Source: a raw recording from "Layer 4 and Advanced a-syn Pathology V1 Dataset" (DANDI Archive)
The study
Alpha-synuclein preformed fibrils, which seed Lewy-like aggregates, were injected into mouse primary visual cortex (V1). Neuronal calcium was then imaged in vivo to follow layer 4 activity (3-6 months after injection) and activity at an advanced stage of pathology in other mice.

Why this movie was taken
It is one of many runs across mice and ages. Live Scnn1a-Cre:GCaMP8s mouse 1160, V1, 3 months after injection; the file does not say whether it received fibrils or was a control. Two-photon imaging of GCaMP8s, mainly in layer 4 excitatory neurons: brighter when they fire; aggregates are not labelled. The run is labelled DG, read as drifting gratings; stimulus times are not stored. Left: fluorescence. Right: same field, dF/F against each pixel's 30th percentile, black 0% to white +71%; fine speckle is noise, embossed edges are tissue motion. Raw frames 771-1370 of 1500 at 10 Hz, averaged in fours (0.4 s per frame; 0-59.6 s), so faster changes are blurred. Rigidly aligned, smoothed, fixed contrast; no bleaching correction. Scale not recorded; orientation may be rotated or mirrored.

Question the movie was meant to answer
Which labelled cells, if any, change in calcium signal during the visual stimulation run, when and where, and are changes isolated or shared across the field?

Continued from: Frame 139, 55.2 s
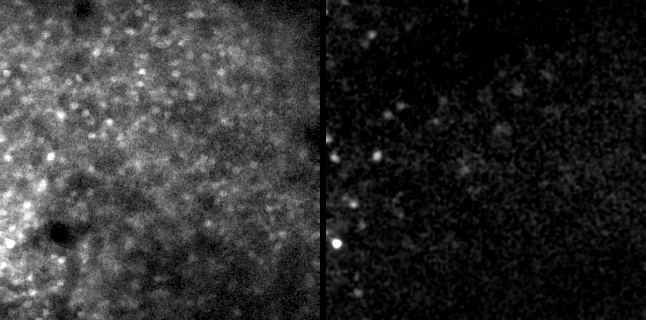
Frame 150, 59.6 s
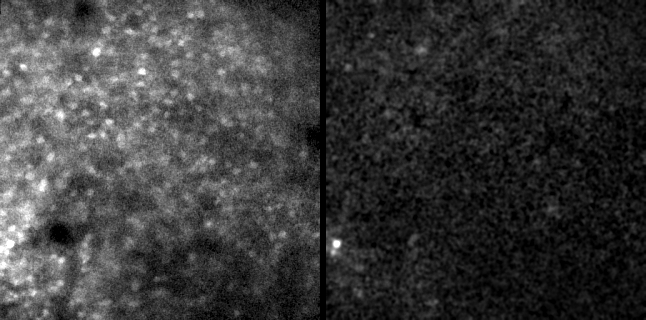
Most of the layer 4 group falls silent, while the edge neuron beside the lower gap stays very bright from 53.2 s through 59.6 s. More than six seconds near display saturation means it probably kept spiking, though saturation hides any change in its rate. A weaker spot just beside it at 59.6 s may be its companion.

The adjoining pair between the gaps and mid-field brightens again at 56.0-56.4 s and remains distinct when background dF/F collapses at 56.8 s. One then fades by 58.0 s, while the other, at the site that was active at 0 s, lasts until 58.8 s, so even close neighbours end differently. The soma beside the upper gap also strengthens at 56.0 s, then declines. Small somata within the upper mid-field haze stand out at 56.4-56.8 s, which supports weak local firing there. One already-bright upper-field soma rises modestly from 58.0 s.

Background dF/F keeps swinging with little blur. Quiet somata gain little more absolute light than their surroundings when it rises, so a change in imaging gain is unlikely; neuropil activity, out-of-focus fluorescence or stray light remain possible. Across the run, somatic activity is mostly sparse and staggered, with occasional partly shared recruitment, and several neurons fire again at the same sites many seconds later; visual drive remains unproven.

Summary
Layer 4 excitatory neurons in V1 receive visual thalamic and local cortical input. When they spike, calcium enters and GCaMP8s brightens; as firing stops, calcium is cleared and the signal falls. Here most somata stay near baseline at any moment, while small, changing sets fire: of about 385 detectable somata, roughly one in six rises clearly at some time. One soma between the vessel-like gaps and another at the field edge are active at 0 s. Neighbouring edge neurons burst from 4.8 s, and scattered cells follow at 10.0-15.2 s. Single neurons or small groups dominate from 17.6 to 33.6 s. Two broad recruitments of about a dozen clearly active cells each follow. The first begins at 38.0-38.8 s, with one member strong until 43.6 s. A neuron across the field fires strongly at 48.4-49.6 s. The second, near the two gaps, builds from 51.6 s and leaves one edge neuron very bright from 53.2 to 59.6 s. Background dF/F swings repeatedly: displacement explains some swings. Others come with sharp somata whose contrast does not scale with the swing, which argues against a change in imaging gain and leaves neuropil activity, out-of-focus fluorescence or stray light.

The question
The movie answers this partly. Labelled neurons clearly change their calcium signal: compact somata rise and fall while neighbours do not, as at 0, 12.4, 40.4, 49.6 and 59.6 s. Changes are mostly isolated or staggered. Partly shared recruitment occurs at 38.0-40.4 s, mainly from the upper gap across the upper field, and at 51.6-56.4 s, mainly on the side near the gaps. Field-wide swings do not establish shared firing; at 23.2 s the background rises with somata sharp, but few cells stand out. In other mice, neuropil in V1 layer 2/3 follows gratings and also fluctuates coherently without them (PMC5519560). Without stimulus times, visual drive and orientation preference cannot be tested. With treatment unknown and aggregates unlabelled, the movie says nothing about fibril effects.

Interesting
First, neurons recruited together fall silent at different times: the 38.0-38.8 s group and the edge neuron of 53.2-59.6 s show this. They could differ in input, adaptation, inhibition or calcium handling. I am confident of the unequal durations, not the cause. Repeated timed gratings with cell-attached recording would separate spiking from clearance.

Second, bursts begin just before the main tissue motion at 4.8 and 17.6 s, whereas the 27.2-27.6 s burst starts after slight smearing at 26.8 s and the motion at 23.6 s has no clear burst before it. Arousal or movement could recruit these cells, but so few cases could be chance. Confidence is low. Pupil, running and face recordings, including in darkness, could test this against shuffled motion times.

Third, bursts recur at the same sites. The neuron between the gaps fires strongly at 17.6, 27.6 and 38.0 s and weakly at 48.4 s, about 10 s apart; one across the upper field fires at 24.8, 29.6 and 38.4 s; and the soma active at 0 s fires again near 54-59 s. Repeated stimuli or intrinsic excitability could explain this. Confidence is high for recurrence, low for cause and for any regular interval. Cell tracking aligned to stimulus identity, with blank-screen runs, would test it.

